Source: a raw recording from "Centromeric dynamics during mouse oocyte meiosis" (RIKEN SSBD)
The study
The dataset consists of confocal time-lapses of mouse oocytes on SUMO, PIAS ligases, Sgo2 and PP2A at centromeres, and on centromeric cohesion.

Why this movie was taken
It is one of eight recordings listed together, four with a dominant-negative PIAS tethered to kinetochores through what is, by its name, a cleavable Rec8 fragment (Rec8f) and four with a non-cleavable one (Rec8f(nc)), presumably for comparison. This oocyte has the cleavable version, mNeonGreen-PIAS(dn)-Rec8f-CENP-C. Left panel: fluorescence, green for mNeonGreen on the fusion, magenta for H2B-mCherry (chromosomes), a maximum projection of 10 planes 2.6 µm apart. Right panel: transmitted light, middle plane only. The field is 30 µm wide (0.119 µm per pixel). There are 145 frames about 5.58 min apart, 0 to 803.2 min, with no printed clock; the stage at the first frame is not recorded. Four frames are missing (black). Whole-field jumps are probably re-centring. Images are smoothed (gamma 0.8) with one fixed contrast per channel, so a weak channel can be mostly background; bleaching is uncorrected. Nobody selected this recording for what it shows, so it may be uneventful.

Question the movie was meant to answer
Where and when is the tethered fusion visible, and how do the chromosomes behave over the recording in an oocyte expressing it?

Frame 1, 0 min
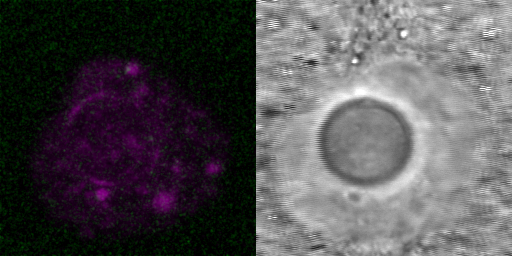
This oocyte is still in prophase I, with its germinal vesicle intact. The nucleus measures roughly 24 µm across and holds one smooth, dense nucleolus of about 11 µm, with granular cytoplasm outside it. H2B-mCherry fills the nucleoplasm faintly and concentrates in a few compact clumps, probably pericentromeric heterochromatin where several centromeres cluster, and in arcs along the nucleolar surface. Chromatin wraps the nucleolus only partly, and individual bivalents have not condensed.

In mouse oocytes generally, rising CDK1 activity breaks down the germinal vesicle, the nucleolus dissolves, and bivalents condense and align on a spindle. At anaphase I, separase cleaves Rec8 along chromosome arms, while Sgo2 and PP2A protect centromeric Rec8 so that sister chromatids stay joined until meiosis II.

In the fusion, CENP-C should anchor dominant-negative PIAS at kinetochores, so as to perturb SUMO ligation there. If the Rec8 fragment is cut by separase, mNeonGreen-PIAS should leave the kinetochores around anaphase, limiting the block to the period before cleavage.

At present mNeonGreen hardly exceeds background, apart from a faint focus beside one heterochromatin clump at the nuclear edge and perhaps one or two weaker ones. These could be centromeres, but the fusion has probably not yet accumulated much, or lies below this display's threshold.

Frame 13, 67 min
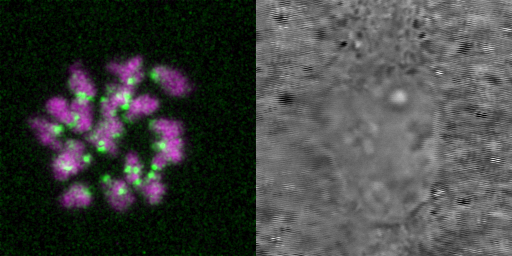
The oocyte has resumed meiosis and entered prometaphase I. The germinal vesicle is still round at about 22 min. By 33 min the nucleolus has shrunk slightly and its rim has become uneven as chromatin draws into thicker strands. By 45 min the nuclear outline is gone and the nucleolus has collapsed to a remnant of about 2.5 µm, leaving a granule-poor zone. This timing fits the CDK1-driven breakdown described earlier. Condensation concentrates H2B-mCherry into compact bodies, and by 67 min many separate bivalents can be told apart in a looser, ring-like cluster.

The fusion appears abruptly between 33 and 45 min, then sharpens into bright, often paired foci at chromosome ends, as expected for telocentric mouse centromeres. Many peripheral bivalents have their foci inward and arms outward, suggesting that early microtubule forces already act on kinetochores, though no spindle is visible. Such rapid onset makes slow synthesis alone, suggested earlier, less likely; probably envelope breakdown admits cytoplasmic fusion, or CDK1 activity strengthens CENP-C binding. Centromere compaction would add brightness.

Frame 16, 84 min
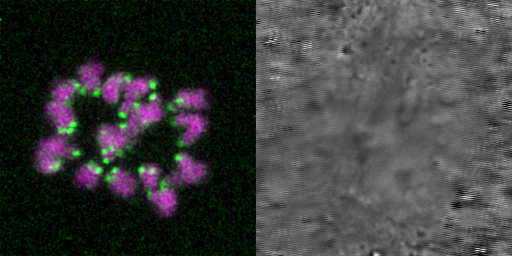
The bivalents are sorting into a hollow belt around what is probably the nascent spindle. At 67 min one chromosome-free space was obvious. By 84 min a second has opened, and a file of bivalents runs between the two. The cluster stays about 20 µm across, so the bivalents rearrange rather than spread.

Most peripheral bivalents now turn their mNeonGreen foci toward these spaces and their arms outward, strengthening the earlier hint of microtubule forces. In mouse oocytes generally, early prometaphase chromosomes form such a belt, with arms pushed outward and kinetochores held along the sides of microtubules. Several bivalents carry both foci on the same inner edge, only a few micrometres apart, so they do not yet look bioriented, although the projection hides depth.

The fusion stays sharply at centromeres without obvious loss, as expected if separase is still inactive. It therefore does not prevent this early congression. The clear zone loses its distinct edge as cytoplasm probably mixes in.

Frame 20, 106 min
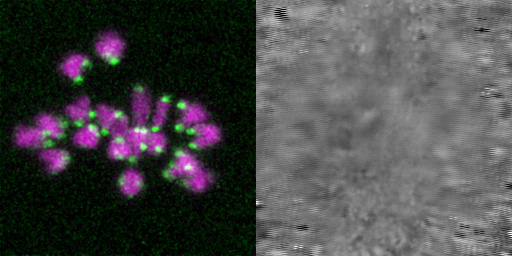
The bivalents are gathering into a broad, still uneven equatorial band. The two chromosome-free spaces close progressively, and the ring-like cluster becomes a belt about 24 µm long and much flatter. Rotation of the belt toward edge-on could account for part of this.

Opposing spindle forces probably now act on some bivalents. A slender bivalent with an mNeonGreen focus at each end appears by 95 min, and by 106 min two lie side by side across the band, roughly 3.5 and 5 µm long. This suggests that homologous centromeres are being pulled toward opposite poles, while chiasmata and arm cohesion resist. Their direction puts the likely spindle axis across the belt, although no spindle is resolved. At the belt's ends, several bivalents stack their foci along the same axis with arms outward, so some may be starting to biorient.

Two bivalents remain well off the band, foci toward it; a third straggler has probably joined. The fusion stays on centromeres, giving no sign of cleavage.

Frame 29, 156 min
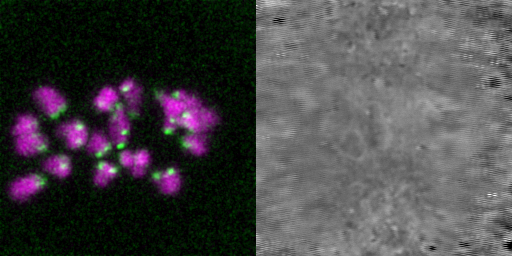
The bivalents are still searching for stable attachments: the stragglers come in, but the band does not tighten. By 145 min the two outlying bivalents have moved several micrometres, foci leading, to one end of the belt, probably carried by kinetochore-bound microtubules. The third stays at the margin. The belt keeps its length of about 24 µm but loosens, with gaps opening between bivalents and a tight group gathering at the opposite end. The flattening at 106 min was therefore not lasting congression, although tilt of the belt could contribute.

Near the middle, two slender bivalents come to lie nearly end to end by 134 min. At 156 min one still spans about 4.5 µm between foci, consistent with tension, while its neighbour looks shorter, perhaps tilted. Most others keep both foci on one side, often inward, so biorientation looks limited. In mouse oocytes generally, this takes hours of repeated attachment correction.

The fusion stays on centromeres and homologs stay paired, giving no sign of separase activity.

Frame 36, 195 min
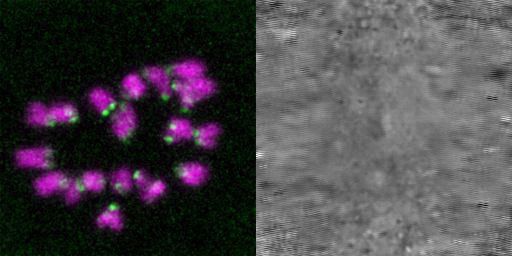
The bivalents are now displayed as a ring around a single clear interior, most with mNeonGreen foci facing inward and arms outward. The ring stays about 24 µm long while its short dimension grows from about 14 to 20 µm. A gap widens on one side between 162 and 178 min, and by 195 min the bivalents on the other side have parted too, joining the clear spaces. Constant length with growing width fits the belt tilting toward end-on, so the loosening noted at 156 min was probably partly the start of this turn. An enlarging microtubule mass pushing the arms outward could also contribute; no spindle is resolved.

One bivalent remains inside the ring, with weak foci toward opposite ends, and another lies outside, its focus inward. If the spindle axis now runs largely through depth, the projection would hide stretch, so biorientation cannot be judged here.

Some foci look weaker at 195 min, possibly from depth or overlap. Paired homologs and persisting foci still argue against separase activity.

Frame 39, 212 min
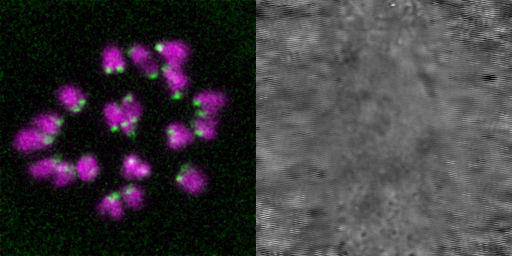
The bivalents remain in prometaphase and spread around a rounder ring instead of congressing. Several neighbours on one side part outward while a bivalent with bright, paired mNeonGreen foci hardly moves, so by 206 min it lies inside the ring beside the earlier inner bivalent. It was probably left behind rather than transported in. The former outlier closes up slightly as a neighbour moves out to join it. A growing microtubule mass could push the arms outward, but further belt tilt would look similar.

Most rim bivalents still point their foci inward, often both together. The slender inner bivalent spans roughly 4–5 µm between end foci, and two on the rim span about 3.5–4 µm, suggesting tension on a minority, though overlap confuses the inner group. These lengths in the image plane argue against a purely end-on spindle.

Several foci that looked weak at 195 min are bright again, favouring depth or overlap over loss of the fusion. No homologs visibly separate.

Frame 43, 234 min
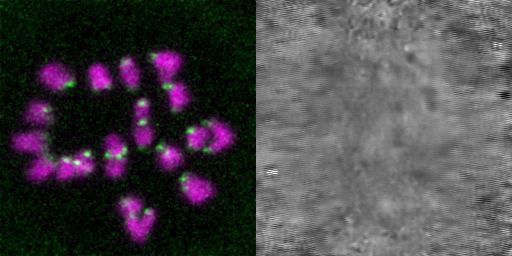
The oocyte stays in prometaphase, with bivalents still changing position and partners rather than settling onto a plate. The ring breaks up around its centre. The inner group rotates, then by 229 min one part extends into a column about 5 µm long. Between 229 and 234 min its former neighbour leaves, moving nearly 3 µm toward a rim bivalent, with its mNeonGreen foci leading until the two bivalents' foci nearly meet. This fits kinetochores pulled along microtubules, though rotation in depth could contribute.

The column carries foci within its length as well as at its ends, so it is probably two short bivalents end to end; the 4–5 µm stretch I read as tension at 212 min may therefore have been overlap. On this reading I count about 20 bodies, the normal mouse bivalent number.

Nearby rim bivalents shift inward while a pair stays outside, opening a gap. Most foci still face clear spaces, so biorientation looks limited. The fusion remains centromeric and pairing looks intact, with no sign of separase activity.

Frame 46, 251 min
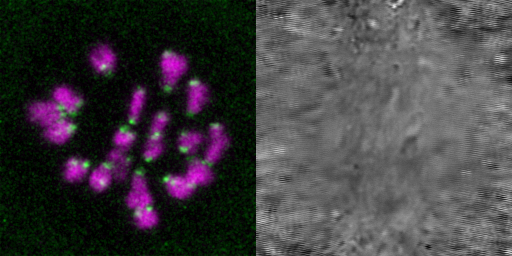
Some bivalents are probably starting to biorient, and they are moving inward from the rim as they do so. One at the rim becomes slender by 240 min, with mNeonGreen at both ends. By 251 min it has moved nearly 4 µm relative to its neighbour into the ring, brighter end leading. It now lies parallel to the inner column, and both also show faintly in transmitted light, which places them near the middle plane. On the rim opposite the emptier side, about three bivalents, some already like this at 234 min, carry foci at opposite ends roughly 4 µm apart, along nearly the same axis. This suggests a shared spindle axis in the image plane.

Elsewhere attachment looks incomplete. Three bivalents bunch with foci inward, one is left outside, and one of the low outlying pair extends toward the centre, foci leading.

The column briefly becomes an oval with paired foci toward each end, so my two-bivalent reading is less secure. The fusion stays centromeric, without visible homolog separation.

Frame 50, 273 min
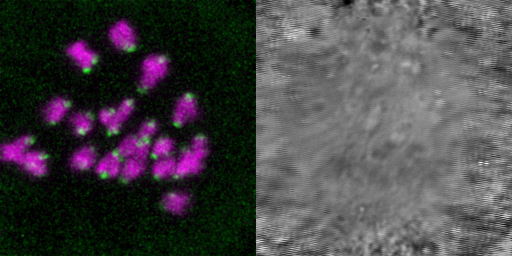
Some bivalents are now gathering into a partial plate, but congression is lopsided. The low bivalent that was extending foci-first at 251 min has separated from its partner by 257 min, with mNeonGreen at both ends, and by 262 min it has joined the central group. Its partner stays behind as a straggler. This sequence fits kinetochore-led transport followed by opposing attachment. The central bivalents pack side by side mostly by 262 min, then shift only modestly.

In this group many foci lie on opposite sides along one oblique axis. The slender inner bivalent, about 4 µm long, and two bivalents beyond the group follow a similar axis, so biorientation probably precedes full alignment for some.

The bunched bivalents noted earlier come apart, and others remain scattered on one side, several with both foci facing inward. The whole set still spans about 24 µm, so this is not metaphase. The fusion stays centromeric and no homologs visibly separate, giving no sign of separase activity.

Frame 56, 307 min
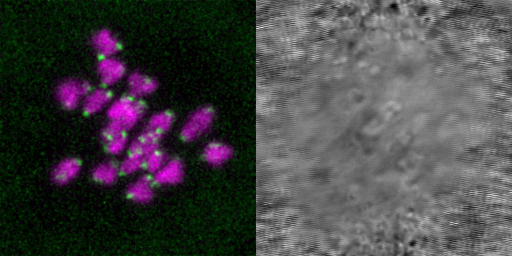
Orientation is getting ahead of alignment: more bivalents now line up along one shared oblique axis, but they still sit at different places along it. The partial plate noted at 273 min did not hold, since by 290 min gaps separate its members and many are slender, with mNeonGreen toward opposite ends. By 296-301 min about three bivalents form an end-to-end file of roughly 11-12 µm. Such a file suggests that opposing forces orient bivalents along the spindle axis before bringing them to its equator, although the projection could superimpose different depths.

By 307 min the file has become less regular, and most bivalents occupy a broad band running across this axis, with outliers on both sides. One of these outliers spans about 5 µm between end foci, so it is probably under tension. The upper bivalents bring their foci together by 290 min and then spread apart again, consistent with attachments still being remodelled.

This remains prometaphase. The fusion stays centromeric and no homologs visibly separate.

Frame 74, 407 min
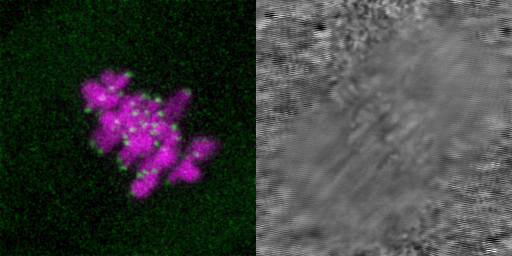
The oocyte now builds a plate that lasts, reaching late prometaphase or an imperfect metaphase I about six hours after envelope breakdown. The low outlier joins by 324 min, and by 357 min most bivalents lie side by side along the earlier oblique axis, with mNeonGreen foci on both flanks of the band. Many are therefore probably bioriented. Oblique striations in transmitted light, clear from about 374 min and crossing the plate in a granule-poor zone, probably show the spindle and support that axis.

Congression is not one-way. One bivalent with its foci facing poleward at 340 min moves roughly 4 µm farther out by 357 min, returns with foci at two ends at 374 min, and has merged with the plate's end by 390 min. This suggests one-sided attachment, then correction.

At 407 min the plate is about 18 µm long, but a slender bivalent and two end bivalents remain displaced toward one pole. The fusion persists at centromeres, but its foci have dimmed gradually to roughly half their contrast at 106 min, while H2B-mCherry has not faded. Bleaching of mNeonGreen or slow loss from kinetochores could cause this. No homologs separate, so separase probably remains inactive and the dimming is unlikely to be its cleavage.

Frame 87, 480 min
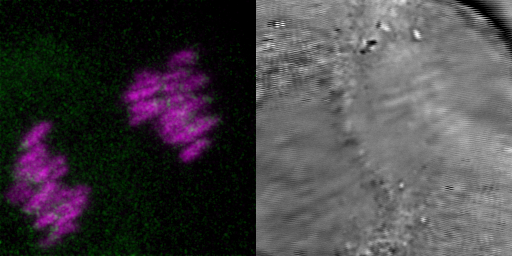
The oocyte completes congression, then enters anaphase I about seven hours after envelope breakdown. By 446 min the displaced bivalents have rejoined the plate, with mNeonGreen foci on both flanks, although one slender bivalent still protrudes at 469 min. At 474 min the set broadens along the spindle axis with foci still on its outer flanks, so homologs are probably beginning to part. By 480 min they form two similar sets about 17 µm apart, with no visible laggards. Loss of arm cohesion must therefore be abrupt and nearly synchronous, as expected when APC/C frees separase to cut Rec8.

Over the same step, the fusion's centromeric foci dim quickly, losing about half their contrast between 469 and 480 min, more than H2B-mCherry does. This is the loss predicted if separase also cuts the tethered Rec8 fragment, releasing mNeonGreen-PIAS. Depth and blur from fast movement clearly contribute, however, because companion oocytes carrying the non-cleavable fusion show a similar dip at this step. The fusion's presence thus did not prevent homolog separation. Whether sister centromeres stay joined is not resolved.

The oocyte edge now lies about 5 µm from one set, suggesting a peripheral spindle. Granules between the sets may mark early cytokinesis.

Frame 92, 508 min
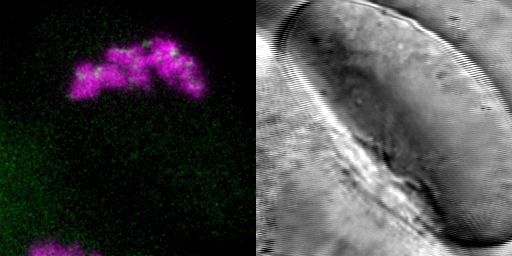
The oocyte completes anaphase I and extrudes its first polar body within about half an hour of homolog separation. The boundary first appears at 485 min between the chromosome sets, so the granules at 480 min probably did mark the cleavage plane. An actomyosin ring presumably drives it. By 496–502 min a gap lies between the oocyte and a flattened polar body, about 35 by 17 µm at 508 min; final abscission is not resolved.

Spindle elongation and polar body outgrowth probably push the sets from 17 to about 27 µm apart by 496 min. The oocyte's set becomes a rosette with a central hole, then mostly leaves the view. The polar body's set forms a thin, compact arc.

Weak mNeonGreen foci persist in both sets, and at 508 min many lie along the polar body arc's outer side, as expected if centromeres led poleward. Their contrast stays at roughly half the level just before anaphase even as H2B-mCherry brightens again, so blur alone does not explain the loss. This fits partial release by separase, with uncut or newly bound molecules remaining. It is not proof, because non-cleavable fusions in companion oocytes also weaken after anaphase, though they recover to a larger share of their earlier level. The fusion does not prevent cytokinesis here.

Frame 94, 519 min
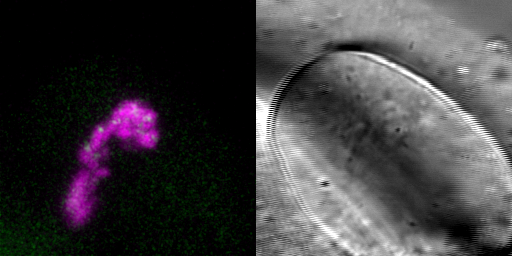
The polar body is settling into a fuller shape after its extrusion. Its side toward the oocyte bulges, and its width grows from about 17 to about 20 µm, as expected if cortical tension rounds a cell freed from the ingressing furrow, although a change in focal plane could contribute.

Its chromosomes stay condensed but rearrange from a shallow arc into a hook about 15 µm tall. One limb thins and continues into a blurred lobe near the side facing the oocyte. Because this lobe lies within the polar body's outline, it probably belongs to the same set, bent or tilted by remaining spindle forces and the cell's changing shape. Overlap in depth with the oocyte's set, otherwise out of view, cannot be excluded.

Small mNeonGreen foci remain on the hook but no longer mainly mark its outer edge, so the poleward arrangement seen at 508 min is loosening or turned. They have not recovered pre-anaphase brightness, which fits lasting but incomplete release.

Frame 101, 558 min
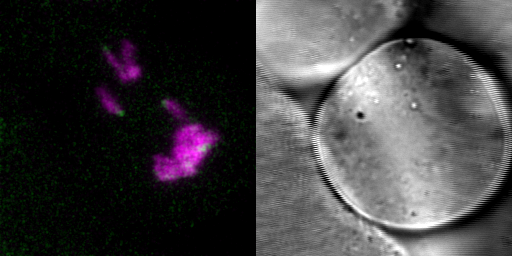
The cell I have been following as the first polar body now divides in two, without orderly chromosome segregation. Until 535 min it fills out while its chromosomes gather into a disc and a separate lobe. Within the next 12 min they split along the cell's long axis into a compact mass and a fainter arc about 17 µm apart, leaving about five bodies between them. By 552 min a furrow cuts between the sets. At 558 min two rounded cells touch, one about 23 µm wide, holding the mass and three or four stragglers; abscission is not resolved.

The mNeonGreen foci on the mass's outer edge suggest centromeres pulled poleward by a new spindle, but foci on the stragglers point in mixed directions, so their attachments are probably erroneous or conflicting. Their mostly single end foci fit either separated sisters or joined dyads, so centromeric cohesion remains unresolved. The rounding at 519 min was therefore probably preparation for division rather than settling.

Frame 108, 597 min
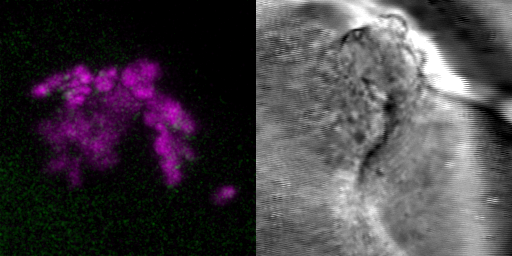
The presumed polar body's chromosomes stay condensed instead of forming nuclei, and its two sets come to lie in one arch, but whether its division has failed cannot be told. Until 580 min the larger cell's chromosomes pack into a compact mass about 7 µm long, and a nearby straggler probably joins it. From 586 min the mass loosens, and by 597 min it has unravelled into a string of condensed bodies meeting the other set.

The two cells keep separate outlines through 575 min. From 586 min the imaged plane moves into granular oocyte cytoplasm, and a notch, then an irregular boundary that fades near the arch, come into view. A regressed furrow or broad bridge could look like this and would let the sets meet. A focus shift, cell rotation or overlap of different depths in the projection would look the same, so the separation seen at 558 min is not disproved. The faint, blurred cluster emerging beside the arch is probably the oocyte's own set at another depth, which supports a shift toward the oocyte.

The chromosomes stay condensed, so M-phase activity probably persists. Weak mNeonGreen foci are scattered without a common direction, arguing against ordered sister separation, and show no recovery.

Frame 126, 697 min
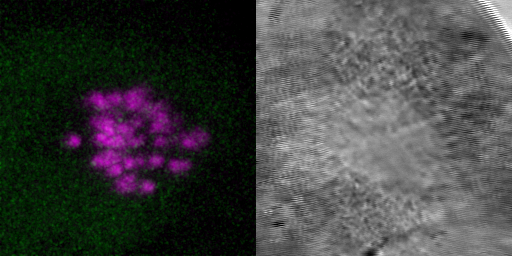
The oocyte's own chromosomes have entered a meiosis II-like state but form no tight plate more than three and a half hours after anaphase I. In other mouse oocytes, plate assembly in meiosis II is complete about two and a half hours after anaphase I onset (PMC6680117), so congression here is probably slow. The blurred cluster at 597 min was indeed this set: it sharpens through 614–647 min and then resolves into separate condensed bodies. By 697 min roughly 20 or more spread over about 17 by 13 µm, with outliers, within a granule-poor zone that is probably the spindle. Sisters separated too early could scatter like this, unable to biorient, but dyads on a plate viewed face-on, or still congressing, would look similar.

The presumed polar body's chromosomes break into a compact mass and a trailing string by 614–630 min, and both are lost from view by about 664 min. They probably leave the imaged volume as the view shifts into the oocyte. Some could instead have joined the oocyte's set, since the mass touches it at 647 min and the plane now imaged shows no boundary between the cells.

mNeonGreen foci hardly rise above background noise at 697 min. H2B-mCherry is dim too, so depth contributes, but the fusion shows no clear reloading at centromeres.

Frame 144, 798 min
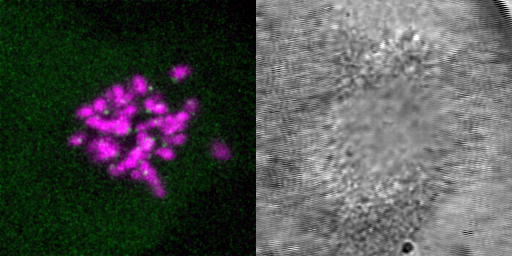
The oocyte remains in a prometaphase II-like state without building a metaphase plate, more than five hours after anaphase I, well beyond the usual two and a half hours (PMC6680117). Its chromosomes keep changing position across about 15 µm. They pack more closely at 781 min with single bodies off both sides, then open again by 798 min with two outliers.

Striations cross the granule-poor zone obliquely from 731 min, and at 764 min several slender chromosomes lie roughly along them. If these mark the spindle, its axis runs largely in the image plane, which weakens the face-on-plate explanation I gave at 697 min. Prematurely separated sisters, unable to biorient, would fit the scatter. The chromosome number does not settle it: at 747 min between about 21 and 29 bodies can be counted, depending on how finely touching lobes are divided, so more than 20 dyads are not established. Slow congression of intact dyads would look similar.

Small mNeonGreen foci look clearer as H2B-mCherry sharpens, and the two brighten together, so better focus probably explains it. They remain sparse and clearly weaker than just before anaphase, so the fusion has not substantially reloaded.

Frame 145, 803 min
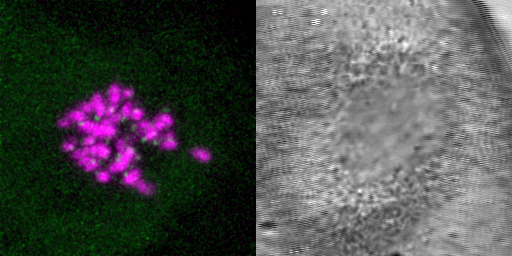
The oocyte ends the recording in the same prometaphase II-like state, with condensed chromosomes still shuffling and no metaphase plate. One of the two outliers seen at 798 min is no longer separate; a small body new to the cluster's edge may be this chromosome, drawn in by nearly 4 µm, though it could have left the imaged volume. The other stays apart. The main group remains about 14 by 13 µm, and a cleft opens on its side toward the remaining outlier, so this is not sustained congression. Oblique striations persist in the granule-poor zone, so a spindle is probably present but holds chromosomes unstably. Prematurely separated sisters would explain this, but remain unproven.

Sparse mNeonGreen foci still mark some chromosomes, several facing the internal gaps. Overall, the fusion is bright at centromeres after envelope breakdown, dims gradually through meiosis I, drops further at anaphase I and then stays weak. The final drop is consistent with separase cleavage, but companion oocytes with the non-cleavable fusion also lose signal then, only less in the following hour, so cleavage explains part of it at most. Some of those oocytes also scatter their chromosomes late, while another oocyte with this cleavable fusion forms a plate, so the late disorder cannot be attributed to the fusion from this recording.

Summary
CENP-C anchors the mNeonGreen-PIAS(dn) fusion at kinetochores, and separase should release it by cutting the Rec8 fragment. The oocyte starts in prophase I and breaks down its germinal vesicle by 45 min, when the fusion becomes bright at centromeres. Its bivalents form a belt and ring (84–212 min), with foci mostly inward. From about 250 min more carry foci at opposite ends, probably because spindle forces begin to biorient them. Lasting congression follows at 324–446 min, after an earlier partial plate falls apart. Meanwhile the foci fade gradually to about half.

Homologs begin to part at about 474 min and form two sets by 480 min, as expected for separase cutting arm cohesin, and the foci weaken further. The oocyte extrudes a presumed polar body by 496–508 min. That cell then divides in a disorderly way (547–558 min); whether the division lasts is unclear because the view moves into the oocyte. The oocyte's own chromosomes stay condensed in a prometaphase II-like state until 803 min, without forming a stable plate.

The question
The movie answers this partly. Location and timing are clear: the fusion barely exceeds background at 0 min, marks centromeres sharply from 45 to 474 min while slowly dimming, and persists as weak foci from 480 min (519 and 803 min). The step at anaphase fits separase cleavage. In companion recordings, 25–60 min after anaphase, foci keep about 46–58% of their pre-anaphase contrast in three cleavable oocytes, this one included, and about 60–83% in three non-cleavable ones. Cleavage may therefore explain part of the loss, but depth, motion and bleaching contribute and the groups later look alike.

Bivalents congress slowly, yet homologs separate without visible laggards and a polar body forms, so this oocyte completes meiosis I. Whether centromeric cohesion is lost, and whether PIAS inhibition causes the late disorder, remains unanswered. Late plates vary between companion oocytes of both kinds, and no oocyte without the fusion is shown.

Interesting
1. The presumed polar body retains condensed chromosomes and divides, splitting them unevenly. M-phase activity and a spindle probably persist there. I am fairly sure of the division, not of whether it later fails, and less sure of the cell's identity. Membrane and tubulin markers over the whole volume would test this, with uninjected oocytes showing how common it is.

2. The oocyte's meiosis II-like set stays scattered more than five hours after anaphase I, although plate assembly is usually complete in about two and a half hours (PMC6680117). Sisters may have separated early and be unable to biorient, or intact dyads may congress slowly. Body counts (about 21–29 at 747 min) do not decide. Chromosome spreads with centromere and Rec8 staining would.

3. The fusion appears at centromeres within about 12 min of envelope breakdown. Nuclear entry of cytoplasmic protein or CDK1-dependent CENP-C binding could explain it. The timing is secure, the mechanism is not. Photobleaching recovery, CDK1 inhibition and a fusion carrying a nuclear localization signal would separate these.

